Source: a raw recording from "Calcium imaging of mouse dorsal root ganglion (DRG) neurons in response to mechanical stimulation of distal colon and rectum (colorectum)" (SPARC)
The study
Colorectum, spinal nerves and DRGs are kept connected ex vivo in 32–34°C Krebs solution. The colorectum is stimulated by distension, mucosal shear and then chemicals, to characterise colorectal afferents and locate them across thoracolumbar and lumbosacral ganglia.

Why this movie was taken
It is one of many recordings, not selected for its content. It shows the L5 DRG of a female mouse, 29.9 weeks, saline group. VGLUT2 sensory neurons express GCaMP6f (brighter when calcium rises); only a small share of a ganglion's neurons serve the colon. The file name suggests graded distension (15 to 60 mmHg steps), but this is not certain; onset times are not recorded. Top: widefield fluorescence, reduced in size. Bottom: same field, aligned, each spot's rise over baseline relative to its surroundings (black none, white 4%), lightly smoothed. The bottom panel hides field-wide changes; focus shifts, movement or debris can also light it up, and rings or crescents appearing when tissue shifts are probably dust. The 175 frames are one in 12 of 2100, so brief events may be missed. There are no time stamps; complete recordings last about 30–35 s. Scale not recorded.

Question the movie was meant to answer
Do any neurons in this ganglion change their calcium signal during the colorectal stimulus, and if so which and when?

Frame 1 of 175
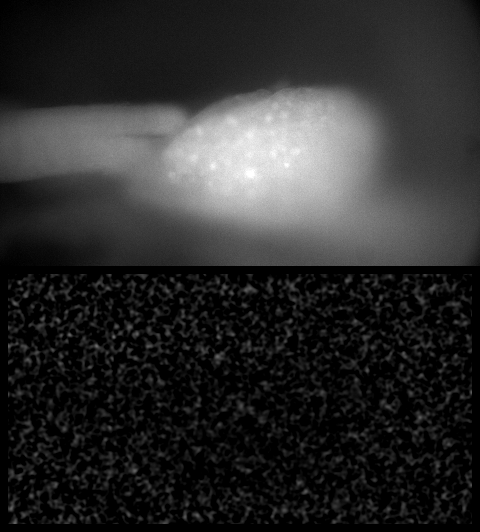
The L5 ganglion is a swelling packed with the cell bodies of sensory neurons, and the two fibre bundles entering one end probably carry their axons as root or spinal nerve; the frame does not show which. Each neuron is pseudounipolar: one axon branch runs to a peripheral target, the other to the spinal cord. In a colorectal afferent, stretch of the gut wall opens mechanosensitive channels in the endings, and spikes travel past the ganglion toward the cord. Spikes that invade the soma open voltage-gated calcium channels, and GCaMP6f brightens, so the soma reports firing that began centimetres away. Distension should therefore pick out a few scattered cells, if any, because most L5 neurons serve hindlimb skin, muscle and joints.

At this moment the ganglion appears to be at rest. Dozens of round somata stand out near its surface above a diffuse glow from deeper, out-of-focus neurons and axons. A few are much brighter, but that steady difference may reflect reporter expression, resting calcium or depth, and does not identify them as active. The rise-over-baseline map holds only fine noise spread equally over ganglion, nerve and empty bath, with no soma-sized spot, so no neuron is detectably responding yet.

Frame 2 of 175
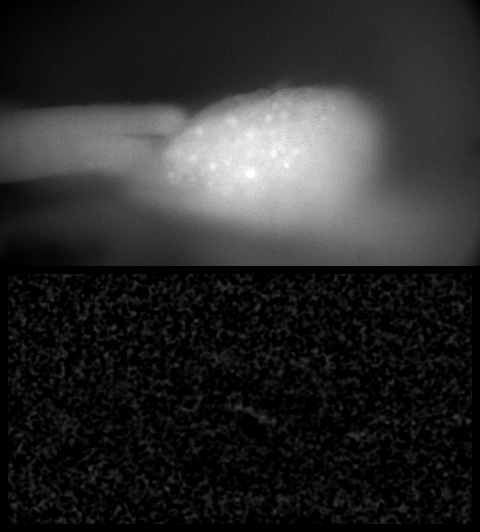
The L5 neurons still appear to be at rest. The same somata stand out with the same relative brightness, including the brightest one, and none has gained a round, cell-sized rise over baseline. Either no distension has reached its afferents yet, or the colonic neurons in view are too few, too deep or too weakly driven to show.

A faint, slanted streak now shows over the middle of the ganglion, with a darker patch along one side. It need not be new: the map's noise has just dropped, and a streak this weak could have been hidden in it. A firing soma should fill in as a compact disc, because calcium entering through its membrane channels spreads through the cytoplasm. A thin bright arc paired with a dark patch instead suggests that the ganglion sits slightly displaced from its average position, probably against fixed dust. An active axon bundle is possible but less likely at this strength, so I would not count it as a response.

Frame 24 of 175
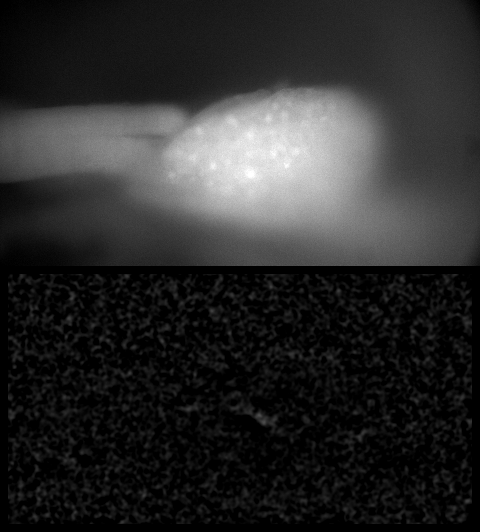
The L5 neurons stay at rest through this interval, probably about four seconds if the recording is of usual length. The same surface somata keep their relative brightness, the brightest one included, and none gains a soma-sized rise over baseline. If distension has already begun, any colonic afferents in view are either not firing enough to raise somatic calcium detectably or lie too deep to resolve. If it has not, this is simply baseline, and the frames cannot separate the two. Spontaneous firing strong enough to show is also absent at the moments sampled.

The slanted streak over mid-ganglion fades away and then returns in the same place, still narrow and beside a dark strip. It never fills a soma, and its coming and going fits the ganglion rocking slightly back and forth, perhaps with bath flow, which strengthens the earlier reading of movement rather than calcium entry.

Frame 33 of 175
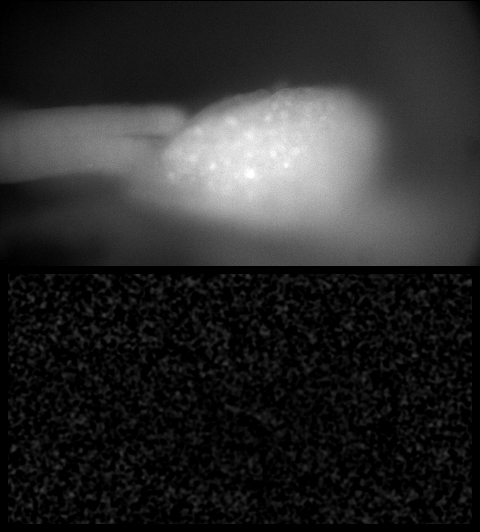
The L5 neurons remain quiet across this interval, roughly a second and a half if the recording is of usual length. The surface somata, including the brightest, keep their relative brightness, and none gains a cell-sized rise over baseline. No afferent in view is therefore firing strongly enough to load its soma with detectable calcium, whether or not the colorectum is being stretched yet.

The slanted streak over mid-ganglion is first at its strongest, dips, recovers for a moment and then fades almost into the noise by the end. This up-and-down course suits a preparation that rocks better than a single calcium transient, which would rise once and decay smoothly, although repeated bursts could look uneven too. Its shape also argues against a neuron: it shrinks as a narrow sliver, with a dark area beside it, without ever resolving into a soma. The ganglion has more probably moved back toward its average position.

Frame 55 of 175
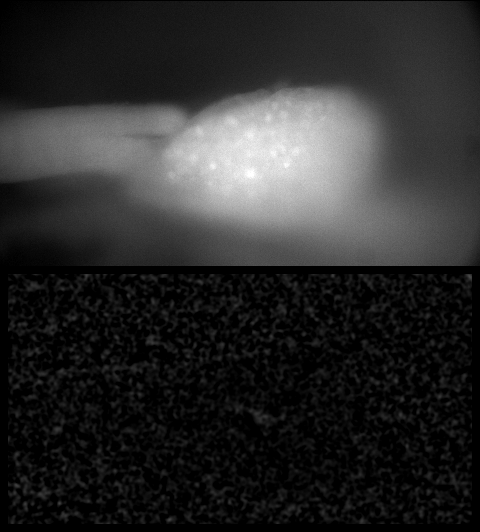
The L5 neurons still show no calcium response over this interval, roughly four seconds if the recording is of usual length. The surface somata keep their relative brightness, and none gains a distinct cell-sized rise over baseline, so any colonic afferents in view are either unstimulated, firing too little to load the soma, or too deep to resolve.

The mid-ganglion streak is lost in the noise for about the first half, then returns in the same place and is slightly broader at its lower end by the close. A weak, partly hidden soma there cannot be excluded, but a new faint line now runs along the upper margin of the nerve. Axons conducting spikes would be expected to brighten within the bundle rather than trace its border, so the whole preparation has probably shifted slightly again. The two features appearing together favour movement over calcium entry.

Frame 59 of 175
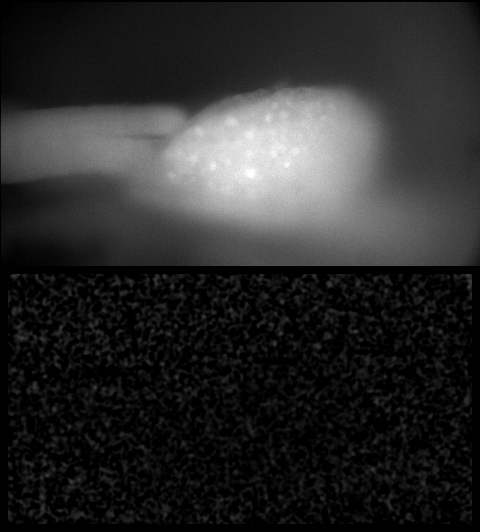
The L5 neurons remain without a detectable calcium response over this short interval, probably under a second if the recording is of usual length. The surface somata, including the brightest, keep their relative brightness, and none gains a cell-sized rise over baseline.

The mid-ganglion streak and the line along the nerve's upper margin persist briefly, then both drop into the noise within one sampled step, about a fifth of a second. That speed is informative: in sensory neuron somata calcium usually takes a second or more to clear after a burst, because a large cytoplasm must be emptied by pumps and mitochondria. A soma and a nerve border would also have little reason to switch off together. The ganglion and nerve have more probably shifted back toward their baseline position, which strengthens the movement reading and makes the partly hidden soma considered earlier less likely.

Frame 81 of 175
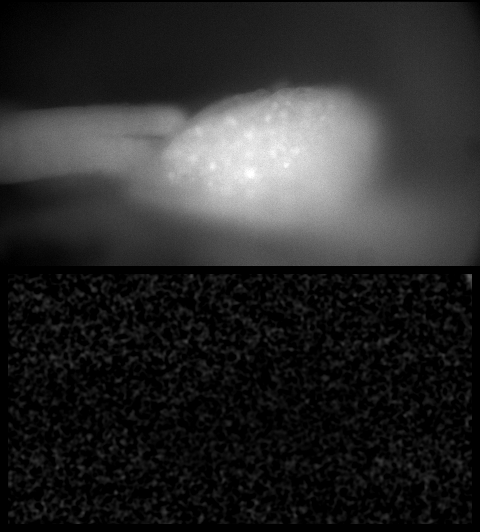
The L5 neurons stay without a calcium response that can be trusted for another four seconds or so, if the recording is of usual length. The surface somata, including the brightest, keep their relative brightness. The spot that rises longest over baseline sits at the extreme edge of the field, outside the ganglion, so it is not a neuron.

Nearly half the recording has now passed. In other preparations, many colorectal distension afferents keep firing while the wall is stretched, and such trains would keep somatic calcium raised long enough to survive this sparse sampling. If stretch has begun, strongly driven, sustained afferents are probably absent from the visible surface layer; deep cells or brief, weak firing could still escape. The mid-ganglion streak returns at most as a trace early on, and later a speck flickers twice just beside its old place, both barely above the noise. They are too weak and brief to show that a neuron fired.

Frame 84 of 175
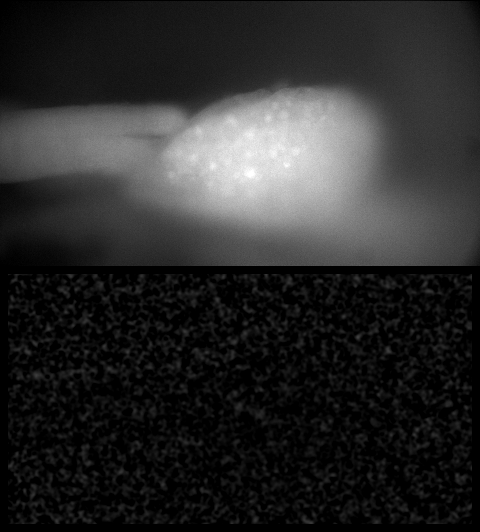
The L5 neurons show no detectable calcium response over this interval, probably a little over half a second if the recording is of usual length. The surface somata, including the brightest, keep their relative brightness, and none gains a round, cell-sized rise over baseline.

The mid-ganglion streak returns very faintly in its old place partway through and is already weaker by the end, barely above the noise. A brief, weak burst in a partly hidden neuron could in principle rise this quickly, since GCaMP6f responds within a few hundred milliseconds. However, the signal again stays a slanted sliver rather than filling a soma, and the spot at the field's edge, outside the ganglion, fades over the same interval. The preparation has therefore probably rocked slightly again. That movement could come from bath flow or from a pull transmitted through the attached tissue, so it cannot be used to time distension.

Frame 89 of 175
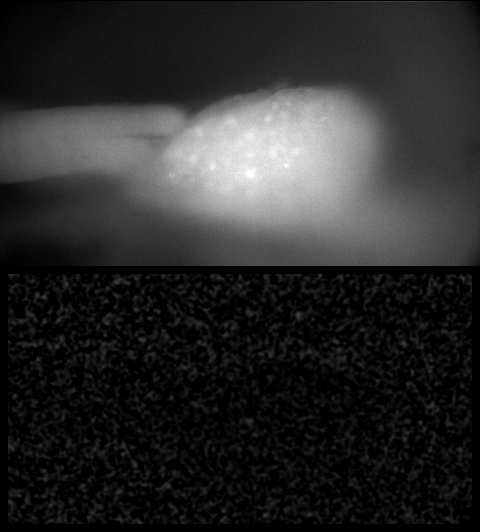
The L5 neurons remain without a calcium response that can be trusted over this second or so, if the recording is of usual length. The surface somata, including the brightest, keep their relative brightness. The mid-ganglion streak is gone almost at once, and a tiny speck flickers just beside its old place, where one moderately bright soma lies. A weak burst in that neuron is possible, but the speck is barely above the noise and fainter than single spikes usually are in this preparation, where each spike raises the signal by over 3% (PMC6513768).

A very faint line along the nerve's upper margin shows slightly more clearly for two sampled moments and then sinks into the noise. It does not rise and fall with the streak here, which slightly weakens the earlier argument from their shared timing, though both are barely above the noise. The line still traces the nerve's border rather than filling the bundle, as active axons probably would, so a small shift of the nerve remains the likelier cause. Nothing here shows that distension has recruited an afferent in view.

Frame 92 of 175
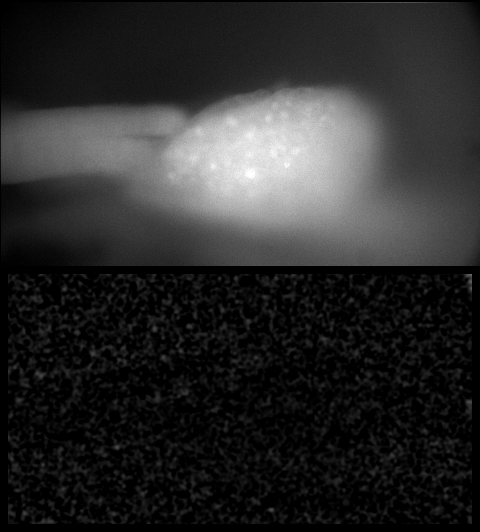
The L5 neurons still give no calcium response that can be trusted over this half second or so, if the recording is of usual length. A compact patch rises at once in mid-ganglion, holds for two sampled moments and is lost in the noise at the next. It falls on a resolved soma at the edge of the earlier streak, about two cell diameters from the brightest one, so a brief burst in this neuron is worth considering. However, as the soma brightens by about 1.5%, the arc where the streak used to lie dims, as if a shadow had slid from one to the other. It also disappears within about a fifth of a second, whereas GCaMP6f in these somata usually takes 1–2 seconds to return to baseline (PMC6513768).

A fainter spot appears at the notch where the upper fibre bundle meets the ganglion, and the field's edge brightens outside the tissue. The whole preparation has also shifted slightly, so movement remains the likelier cause. The other surface somata, including the brightest, keep their relative brightness, giving no sign of sustained afferent firing.

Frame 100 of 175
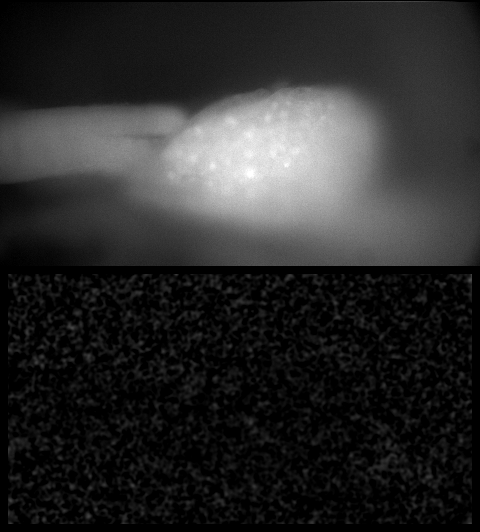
The L5 neurons still give no calcium response that can be trusted over this interval, about a second and a half if the recording is of usual length. The patch returns on the same soma, a moderately bright cell about two cell diameters from the brightest one, stands out for two or three sampled moments, sinks toward the noise and begins to rise again by the end. A neuron firing in short bursts could do this, but the rise is about 1% or less, below the 3% or more that one spike usually produces in such somata (PMC6513768), and the site of the old streak is slightly dark at its clearest.

A faint line along the nerve's upper margin spans the same moments and then also fades, and a diffuse, weak rise follows at the ganglion's blurred far margin, where no single cell is resolved. A small shift in position or focus probably explains all three. No soma shows the sustained rise expected from an afferent that keeps firing during stretch.

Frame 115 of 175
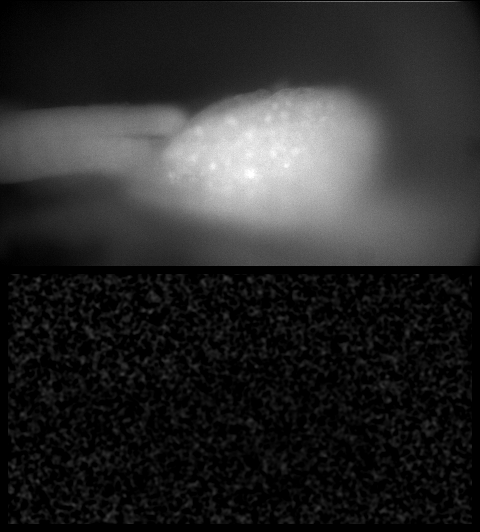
The L5 neurons still give no calcium response that can be trusted over these three seconds or so, if the recording is of usual length. The patch on the same mid-ganglion soma builds for about a second, is clearest there, falls into the noise within roughly 0.4 s, and returns at moderate strength about a second later before weakening. It fills a cell, and a neuron firing in repeated short bursts could look like this.

Three things argue against that reading. At its clearest the soma gains only about 2%, less than the 3% or more expected from one spike, and its fall is faster than the 1–2 seconds these somata usually need (PMC6513768). The arc left by the earlier streak darkens at the same moments, so the soma brightens as its neighbourhood dims, and the weak rise near the ganglion's blurred far margin again accompanies the clearest appearance. The soma has therefore more probably been uncovered by a slight shift than loaded with calcium. No afferent shows the maintained or stepwise growing rise that sustained or graded stretch might evoke.

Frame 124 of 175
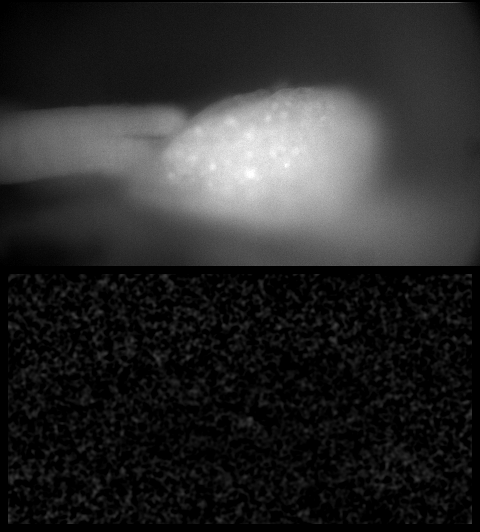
The L5 neurons still give no calcium response that can be trusted over this second and a half or so, if the recording is of usual length. A faint line appears along the nerve's upper margin and now continues onto the upper edge of the ganglion, then sinks into the noise within about half a second. Active axons would brighten inside the bundle, and no group of somata would light only the ganglion's outline, so this continuous contour is good evidence that nerve and ganglion shift together.

The faint patch on the mid-ganglion soma dips early and then stays just above the noise through most of the interval, again with a diffuse rise near the blurred far margin by the end. A plateau this weak, about half a percent, could be low-rate firing, but a small change of position would hold the soma slightly brighter in the same way. The other surface somata keep their relative brightness, so no sustained afferent discharge is evident.

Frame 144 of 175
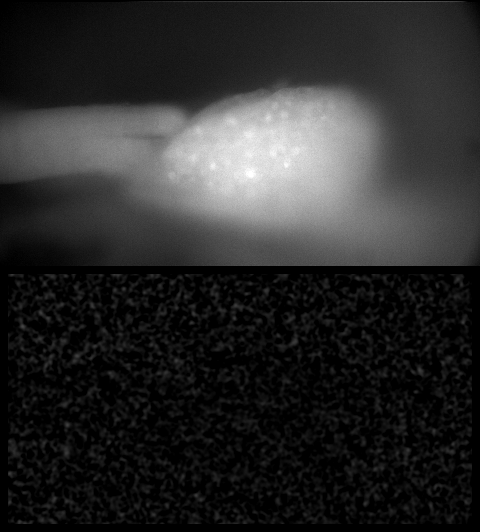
The L5 neurons show no calcium response that can be trusted over these three and a half seconds or so, if the recording is of usual length. The patch on the mid-ganglion soma comes and goes three times, each time for a few sampled moments and weaker than its clearest earlier appearances, and is near the noise by the end. Recurrence at one cell keeps weak repeated bursts possible, but the old streak's site tends to dim when the soma brightens, as in a small shift. The rises do not grow from one to the next, so they give no support to a neuron being progressively recruited.

The other surface somata keep their relative brightness. A few appear as pale centres inside brighter rims, as they have throughout; GCaMP6f is largely kept out of the nucleus in healthy neurons, so this probably shows cytoplasm around a large nucleus.

More than four-fifths of the recording has passed. If pressure has been stepped upward, even the later steps have not evoked a resolvable response in this surface layer; deep neurons or brief, weak firing could still be missed.

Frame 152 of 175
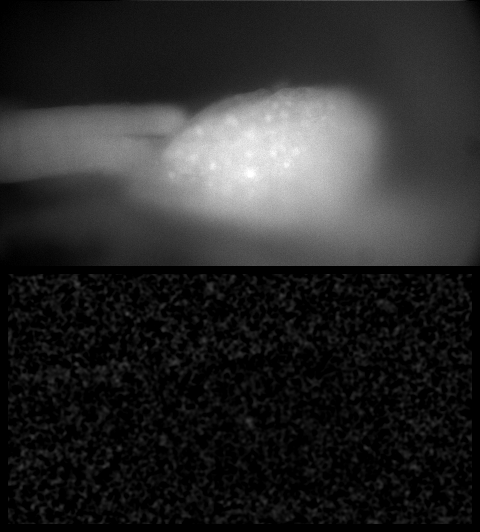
The L5 neurons still give no calcium response that can be trusted over this second and a half or so, if the recording is of usual length. The patch returns about two-thirds of the way through, on the same resolved soma about two cell diameters from the brightest one, lasts several sampled moments and is weaker by the end. That neuron is the best candidate for a weak burst, and half a second of gradual fading is less awkward for calcium clearance than the earlier abrupt losses.

However, the soma gains only about 1%, the site of the old streak again darkens slightly, and a diffuse rise along the nerve's upper margin appears during the same moments. A short slanted line also lights up near the ganglion's blurred far end, where no cell is resolved. The tissue has shifted slightly, so movement or focus remains likelier. The other somata keep their relative brightness, with no sign of a sustained afferent discharge.

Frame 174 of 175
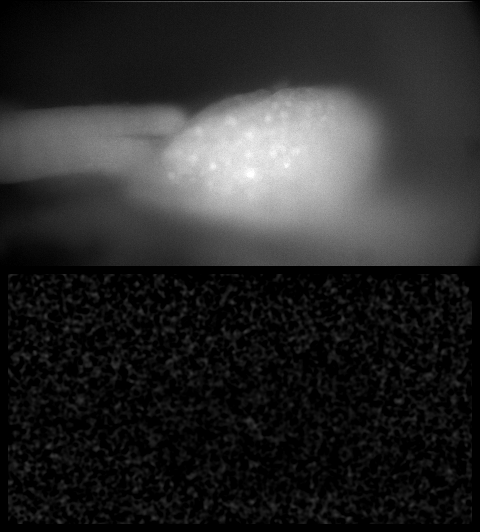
The L5 neurons reach the end of the recording with no calcium response that can be trusted. Over these last four seconds or so, if the recording is of usual length, the patch on the mid-ganglion soma fades toward the noise, flickers weakly and leaves a faint speck at the close. That neuron remains at most an unconfirmed candidate: its rises stayed under the 3% or more expected from single spikes and usually came as the streak's site dimmed, which points to a shifting shadow.

No visible neuron therefore shows a clear, sustained response, and none can be tied to a pressure step. That is plausible for this ganglion: in a similar mouse preparation only 0.9% of recorded lumbosacral colorectal afferents lay in L5, and all seven were high-threshold muscular (PMC6513768). Silence here does not show that the colorectum failed to signal. Deep neurons, brief bursts between sampled frames, or spikes that pass the T-junction without loading the soma could all escape. In another recording of this ganglion at a different focus, one soma brightens by about 3% as a clean disc without a dark partner, so at least one neuron here can report calcium, although its cause is unknown.

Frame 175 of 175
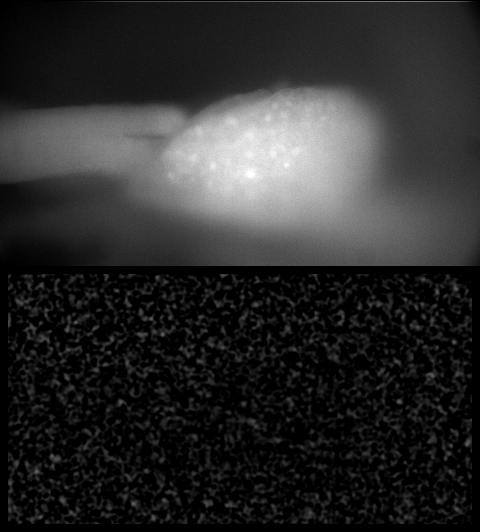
The L5 neurons do not visibly change in this last sampled step, about a fifth of a second if the recording is of usual length. The surface somata, including the brightest and the mid-ganglion candidate, keep their relative brightness, and none gains a cell-sized rise over baseline.

The noise in the map grows stronger over bath, nerve and ganglion alike, much as in the very first frame. Firing afferents would raise calcium in particular somata, not in fluid without cells, so this is not neural activity; the likely cause is that the first and last frames have fewer neighbours in time to be averaged with.

The ganglion therefore ends as it began, with no neuron shown to respond to the colorectal stimulus. The mid-ganglion soma remains only an unconfirmed candidate, and because the stimulus onset is unknown, its brief, weak rises cannot be linked to distension.

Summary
The L5 ganglion houses sensory neuron somata whose axons link peripheral targets to the spinal cord. In a colorectal afferent, stretch opens mechanosensitive channels in the gut wall and spikes travel toward the cord. Spikes that invade the soma admit calcium, so GCaMP6f brightens there. Over about 30–35 s (estimated from usual recording length), nearly all resolved somata kept their relative brightness, and none showed a clear, sustained rise. A slanted mid-ganglion streak was present early, dipped and returned, faded by about 6 s (frame 33), came back, and vanished at about 11 s (frame 59), with only faint traces later. From about 17 s (frame 90), a small patch flickered on and off on one resolved soma at the streak's edge, about two cell diameters from the brightest soma. It was clearest at frames 90 and 105–106, and last stood out around 28 s (frames 148–152). The soma brightened when the streak's site dimmed and the reverse, so the two are probably halves of one effect, a fixed shadow sliding across the cell as the tissue shifted. Faint lines along the nerve and ganglion margins also fit movement. The ganglion ended as it began, without a response that could be trusted.

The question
The movie answers only partly: no visible L5 neuron shows a convincing calcium response, so no responder or onset can be named. Frames 1 and 175 show the same somata without a cell-sized rise. Frame 24 shows the streak, and frame 105 the patch on the mid-ganglion soma. That neuron is a weak candidate, not a responder: its rises reach about 2%, below the 3% or more usual for a single spike, and some vanish faster than the 1–2 s these somata usually need (PMC6513768). The result argues against strong, sustained firing in the resolved surface cells. It does not exclude deep cells, brief bursts between sampled frames or field-wide changes, and without a known onset even stimulation within the recording is unconfirmed. Few responders are expected here: in a similar preparation only 0.9% of recorded lumbosacral colorectal afferents were in L5, all high-threshold (PMC6513768).

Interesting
The mid-ganglion soma may have fired weak, repeated bursts, since the patch returned on the same cell (frames 90–152). Confidence is low, because its brightness mirrors that of the streak's site and a similar pair appears at the same place in another recording of this ganglion. Motion- and dust-corrected traces from all 2100 frames, with a synchronised pressure record and repeated distension, would test this.

Somata differ steadily in brightness, and the brightest stays so throughout. This could reflect reporter expression, resting calcium, poor health or depth. The difference is clear, but its cause is not. Ratiometric calcium imaging, followed by GCaMP staining and subtype and injury markers in the same cells, could separate these.

The resolved neurons show no evident spontaneous bursting. This could mean that these neurons are quiet at rest, or that they are unresponsive or firing below detection. In another recording of this ganglion, at a different focus, one soma gains a clean rise of about 3%, so complete unresponsiveness of the ganglion is unlikely. Confidence is moderate for strong, prolonged activity and low for single spikes. Nerve stimulation or high potassium at the end would check viability, and recordings before distension, with electrophysiology, would measure resting firing.

